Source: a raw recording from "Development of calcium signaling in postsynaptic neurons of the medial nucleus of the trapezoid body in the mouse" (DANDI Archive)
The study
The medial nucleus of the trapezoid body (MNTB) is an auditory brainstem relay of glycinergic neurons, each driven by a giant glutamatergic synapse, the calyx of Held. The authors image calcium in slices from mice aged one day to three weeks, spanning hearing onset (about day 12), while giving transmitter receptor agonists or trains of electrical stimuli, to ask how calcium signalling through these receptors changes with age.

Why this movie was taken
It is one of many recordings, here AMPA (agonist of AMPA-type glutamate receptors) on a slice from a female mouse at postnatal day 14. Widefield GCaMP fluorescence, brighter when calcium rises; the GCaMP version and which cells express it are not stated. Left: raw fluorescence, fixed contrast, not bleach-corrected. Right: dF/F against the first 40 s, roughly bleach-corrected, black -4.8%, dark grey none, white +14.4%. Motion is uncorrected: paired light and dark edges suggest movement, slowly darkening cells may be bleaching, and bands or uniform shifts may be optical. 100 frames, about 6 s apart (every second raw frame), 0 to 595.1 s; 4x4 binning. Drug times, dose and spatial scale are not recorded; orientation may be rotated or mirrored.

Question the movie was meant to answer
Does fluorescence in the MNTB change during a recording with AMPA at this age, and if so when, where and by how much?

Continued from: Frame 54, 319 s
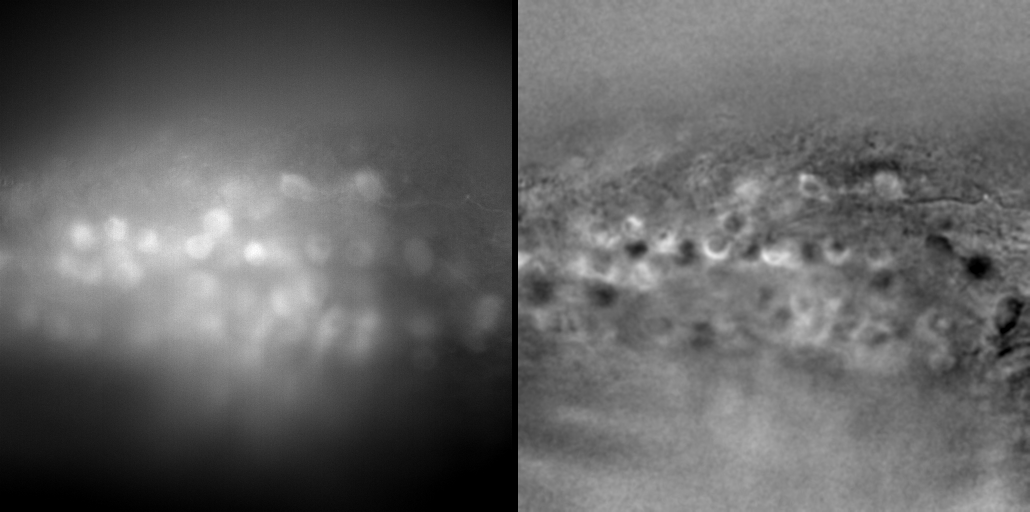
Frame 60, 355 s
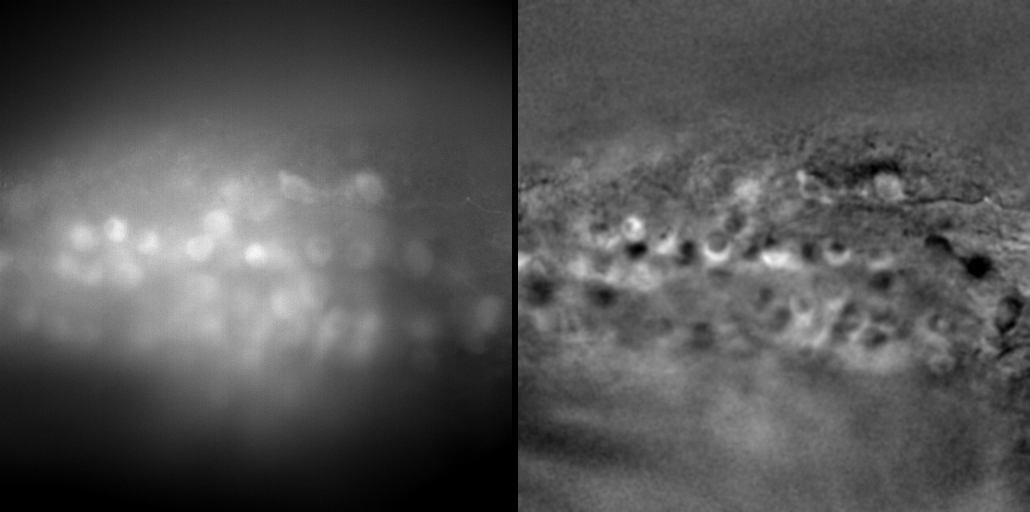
The MNTB is in a late, slowly fading phase, but the neuron that responded first brightens again. Beside a dark gap in the main row, this soma fills in gradually, most clearly from about 337 s, until nearly its whole outline is bright at 355 s. Its gain climbs from about +9 to +11% while most other somata lose a percent or more, and it stands out more in the raw image. The tissue keeps creeping in one direction over these 36 s, but the rise remains when the soma is followed, so sideways movement does not explain it. One half of the soma is much brighter than the other, with a sharp border, so a change of focus or an overlapping cell could contribute. Renewed calcium entry during continuing depolarization would also fit, and would mean that decline is not uniform across neurons.

A nearby soma's centre darkens, while the later-recruited cluster loses a little more of its haze and shows more distinct dark centres, consistent with slowly falling calcium, swelling or defocus. No second wave spreads through the nucleus.

The abrupt dimming of both margins at 355 s again spares the somata and is probably optical.

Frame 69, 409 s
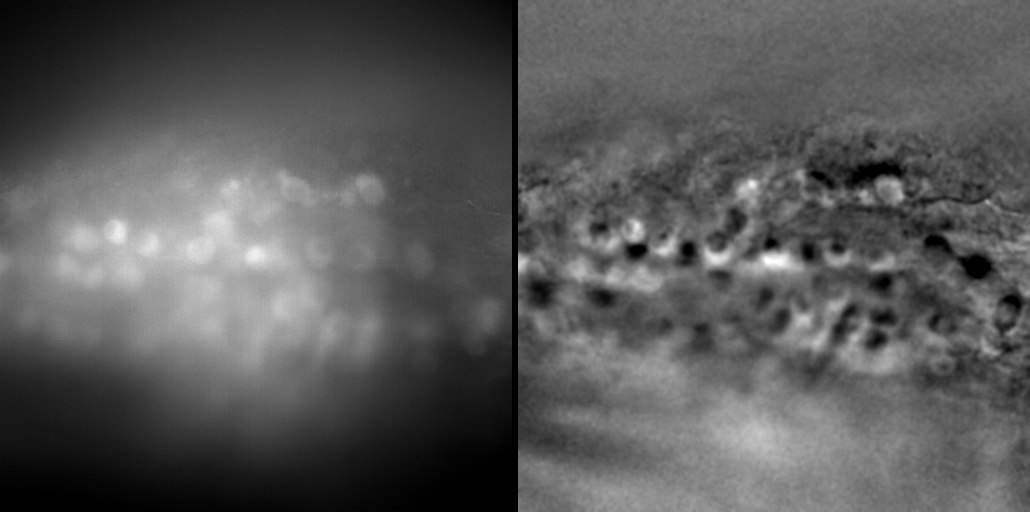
The MNTB neurons show no new wave of calcium entry. The slice creeps steadily, by nearly a tenth of a soma's width over this interval, while the late response persists weakly or fades. Two somata at the outer edge of the band move slightly toward its middle in the raw image, and the dark area behind one of them grows. In the main row, the brightest compact soma gains a dark cap on that same outer side from about 385 s as its opposite side stays bright. Paired edges pointing one way in several cells indicate displacement, so the bright crescents should not be read as calcium confined to one side of a soma.

Focus is changing too. A cluster of small bodies becomes distinct at the outer edge where the blurred patch lit at 168 s, while the later-recruited somata blur. The tissue is probably also moving through depth, by tilting, swelling or focus drift.

The neuron that brightened again holds its gain until about 391 s and slips only slightly by 409 s. Dark centres in the later-recruited cluster deepen gradually, consistent with falling calcium, bleaching or movement.

The blurred glow beyond the band brightens and dims along with the margins, so it is weak evidence for deeper neurons responding.

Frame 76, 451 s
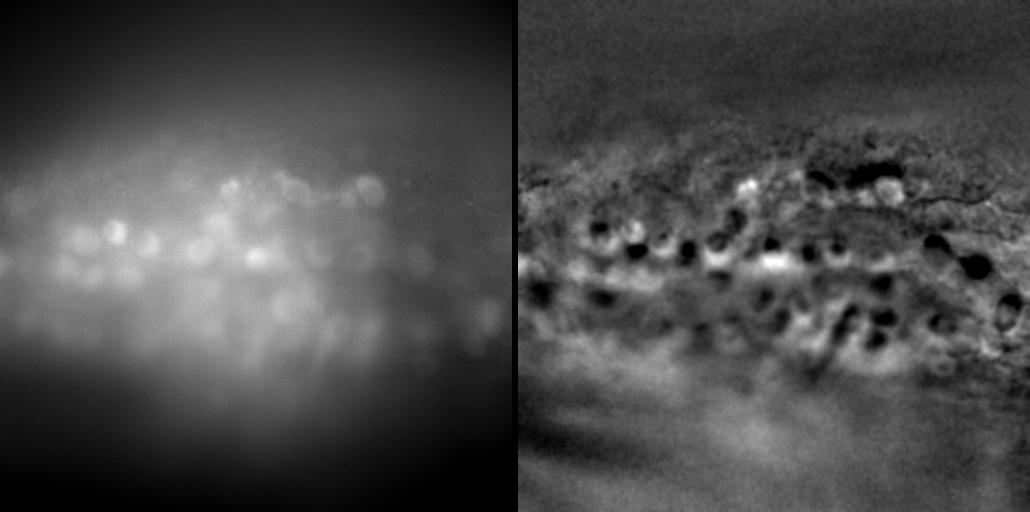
The MNTB neurons stay in their late phase, with no new wave of calcium entry, while the tissue keeps moving. The first responder gradually loses more of its gain, to about +8%, and dark centres spread among the somata, their area nearly doubling. Continued calcium extrusion with little new entry would fit, but so would bleaching or loss of focus: the slice shifts by about another twentieth of a soma's width, and the later-recruited somata blur further. The brightest crescent in the row persists with its dark cap on the opposite side, so it still cannot be taken as sustained calcium alone. The small bodies at the outer edge stand out more strongly, probably as they come into focus.

One faint round soma at the deeper, blurred edge of the band becomes distinct as a pale ring, by roughly 1% over its surroundings. It does not itself brighten; the tissue around it fades. It is therefore weak evidence for a late calcium rise, and slower fading, swelling or a soma moving into focus would look the same.

The margins' repeated dimming and brightening remains probably optical.

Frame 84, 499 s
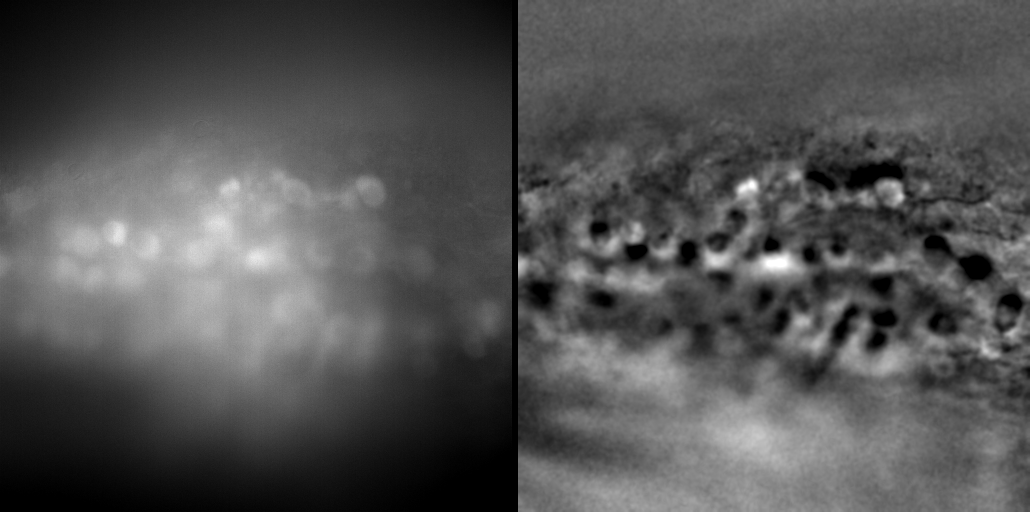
The MNTB neurons show no new calcium entry over these 48 s: no second wave begins, and the main-row crescents keep their places beside their dark caps. The picture is not static, however. The tissue creeps another 4-5% of a soma's width in the same direction, more slowly than before 409 s, and the dark centres widen by nearly half. The first responder falls from about +8 to +6%, and the later-recruited somata continue to blur. None of this reverses, so the neurons have not returned to their starting appearance. A weak response could still be fading, but continued movement, defocus and bleaching could make the same changes with calcium already near rest. Fluorescence in these somata has therefore become a poor guide to whether AMPA remains or has washed out.

The pale ring at the blurred edge of the band remains faint and barely grows, which weakens the case for a late calcium rise there.

The glow beyond the band sinks around 469 s and recovers by 499 s together with both margins, so it is probably a change in exposure or illumination again and not deeper neurons responding.

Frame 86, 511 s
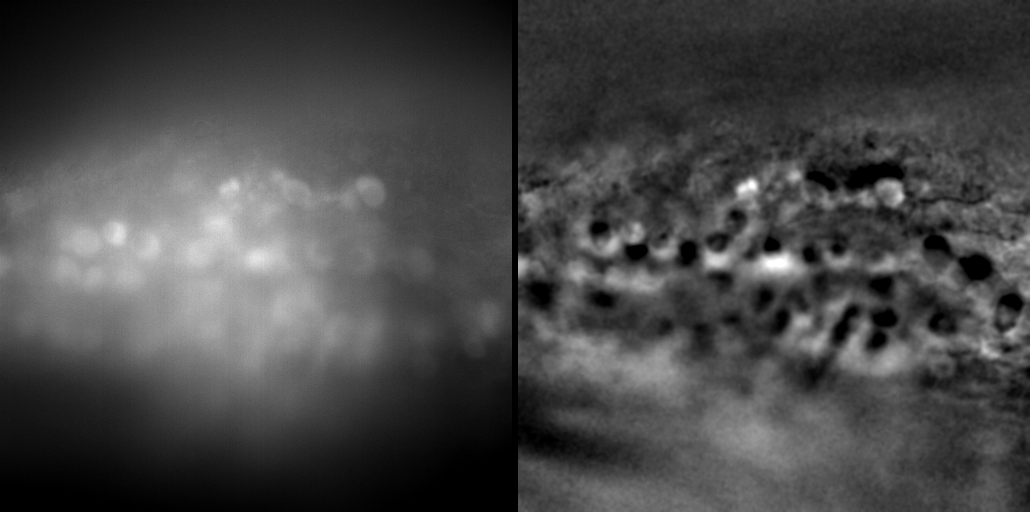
The MNTB neurons change little over these 12 s: the main-row crescents, the dark somata toward the sparse end and the pale ring at the blurred edge all keep their shape, and no cell or fibre newly lights. The dark centres still widen slightly and the first responder loses under a percent, continuing the slow trend of the late phase. There is neither a fresh round of calcium entry nor a visible step toward recovery. That fits a fading response to remaining AMPA, but also calcium already near rest in somata that are shifting, swelling, losing focus or bleaching, and the dF/F cannot tell these apart.

Both dim margins, and the glow beyond the band, lose roughly 3-4% in two steps, at 505 and 511 s, while the somata hold. Deeper neurons losing calcium could dim the glow, but not the cell-poor margin on the other side of the nucleus at the same time, so this is very probably a change in exposure or illumination again and not AMPA washing out.

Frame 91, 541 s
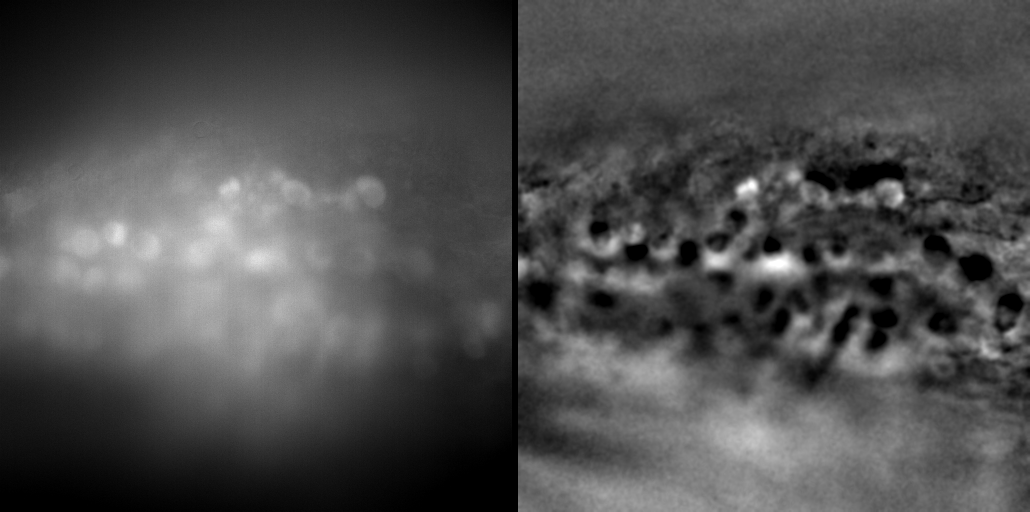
The MNTB neurons show no new calcium entry over these 30 s, but the late drift in their appearance continues. The main-row crescents keep their places, while the dark centres of the later-recruited somata and the dark cells toward the sparse end widen by about a third, and the first responder slips to about +4%. No soma or fibre newly lights. The tissue is still creeping by a few percent of a soma's width and the later-recruited somata are still blurring, so displacement, defocus and bleaching may account for most of this, and no balance between calcium entry and extrusion can be inferred. A cell recovering cleanly from AMPA should have shown its rim and centre converging, and none does, so washout, if under way, has no recognizable effect here.

The margins and the glow beyond the band brighten at 517 s, dim again by 535 s and return at 541 s. The glow rising and falling in step with the cell-poor margin opposite again points to exposure or illumination, not to repeated calcium rises in deeper neurons.

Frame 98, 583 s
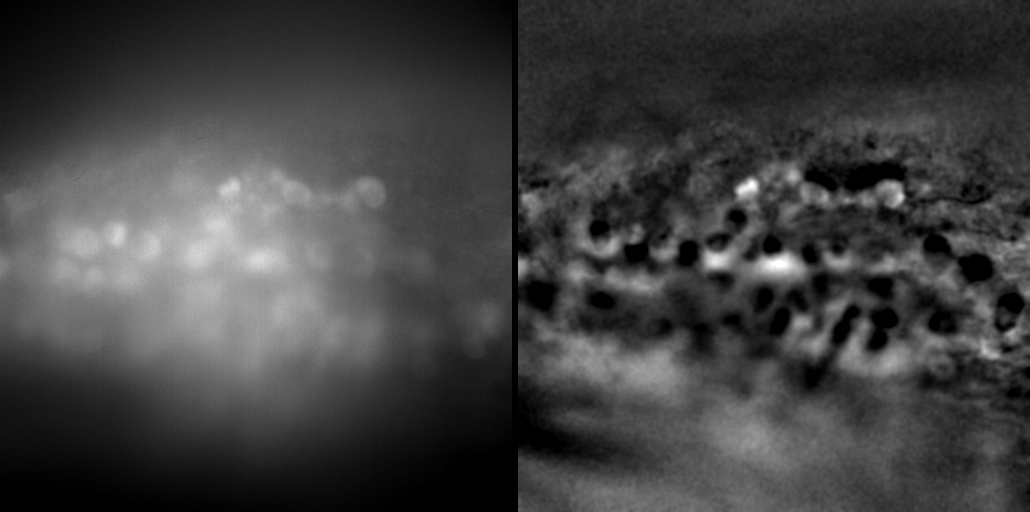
The first responder now loses most of its remaining gain. From about 553 s it falls from roughly +4 to +1%, faster than nearby somata, and its outline dims in the raw image. Its calcium may finally be returning toward rest through extrusion or the end of entry, but the soma also blurs, so it may be leaving focus instead. No soma or fibre newly lights, and no second round of calcium entry begins.

Elsewhere the main-row somata keep their bright crescents and dark caps, while the dark centres of the later-recruited cluster and the dark cells toward the sparse end widen by more than a third as the tissue keeps creeping and losing focus. As the recording nears its end, the nucleus has not returned to its starting appearance. The earlier staggered rise remains the only widespread response seen. Whether it ended through calcium extrusion, inactivation of entry or AMPA washout is still open, because shift, defocus, swelling or bleaching could hold this pattern with calcium already near rest.

The haze looks darker at 583 s, but the margins and the glow beyond the band dim in the same step, so much of that is probably optical.

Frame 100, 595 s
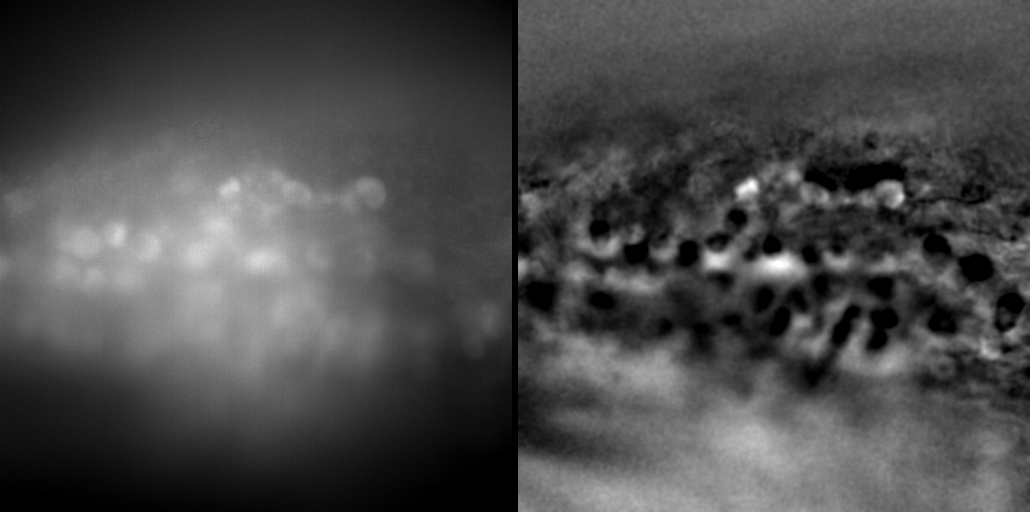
The MNTB neurons barely change over these last 12 s: the main-row crescents and their dark caps keep their shape, the dark somata widen a little further, and no soma or fibre newly lights. The first responder is now close to its starting brightness. Both margins and the glow beyond the band brighten together by a few percent while the somata hold, again probably optical.

The recording therefore ends without the nucleus returning to its starting appearance. Its best evidence for calcium entry remains the staggered rise from about 156-162 s, which reached roughly +10-13% in single somata and swept across the band before fading from about 264 s. It was widespread but not universal, since some somata toward the sparse end never visibly rose. AMPA depolarizing these cells, or entering through their calcium-permeable receptors, probably caused it, though without drug times this is inferred. The late pattern should not be used to measure lasting calcium, because the tissue moved by about four-tenths of a soma's width and lost focus after the response, and bleaching adds to this.

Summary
MNTB principal neurons are normally driven at the soma by the calyx of Held. Bath AMPA bypasses it, and calcium can then enter through AMPA receptors, which have little GluA2 at this synapse early in life (PMC6961283), or through voltage-gated channels opened by depolarization. Somata showed no shared calcium rise before about 156 s, although a scattered subset dimmed from about 42 s. Tissue beside one edge of the band brightened first, at 156 s. Single somata began by 162 s, and one reached about +10% at 168 s. More followed on that side by 186 s, then across the far half by 204-216 s. The band averaged about +6% from 228 to 258 s; single somata peaked at about +13% and the later cluster at +7-11%. This cluster fell to about +4-7% by 307 s, consistent with calcium extrusion, reduced entry or washout. From about 270 s the tissue reversed its creep and moved one way to the end, by about four-tenths of a soma's width, as some cells left focus and others entered it. The first responder brightened again by 355 s and lost that gain by 583 s. The nucleus never returned to its starting appearance.

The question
Yes, with limits. Fluorescence rises in the MNTB from 156-162 s, spreads from one side, averages about +6% across the band at 228-258 s and has fallen to about +4% by 307 s. Single somata gained up to about 13%; background was not subtracted, so true fractional changes are larger. Darkened somata in the main row also rose, partly through haze; some at the sparse end never did. Four other agonist recordings from the dataset, three with AMPA and one with NMDA, begin to rise at about 150-162 s, so scheduled drug arrival is the probable cause, though without drug times or a vehicle control this movie cannot prove it or give a latency. Frames from 307 to 595 s cannot measure calcium reliably because movement, defocus and bleaching contribute. The two-sided margin flicker scales with brightness and spares the middle rows, so it is an exposure or illumination effect; the one-sided brightening from 156 s is not.

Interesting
1. Recruitment swept across the nucleus: half-maximal gain came at about 168-174 s on the early side and 186-216 s on the far side. The order is clear; its cause is not. Drug access is the simplest reading, but threshold or local circuits could add to it: in hippocampus, neurons with calcium-permeable AMPA or kainate receptors respond to agonist tens of seconds before others (PMC12839610). Reversed flow, a co-perfused dye, and tetrodotoxin would separate these.

2. Somata shifted together, developed rims and dark centres, and changed focus as the response faded. AMPA-driven ion and water entry may swell the tissue. Blurring recurred in three other AMPA recordings, strongly in two, but was slight in an NMDA recording from the same animal, which hints at an AMPA effect; with so few slices, focus drift remains a strong alternative. Vehicle controls, volumetric imaging with a calcium-insensitive marker, and lowered chloride would test it.

3. The somata that dimmed early were not one silent class. Those in the main row regained brightness during the response, while some at the sparse end did not. The latter might have few AMPA receptors, strong buffering, poor health or poor drug access, but bleaching or defocus could hide a rise. Ratiometric imaging, a final high-potassium challenge, and patch recording followed by cell identification could tell.

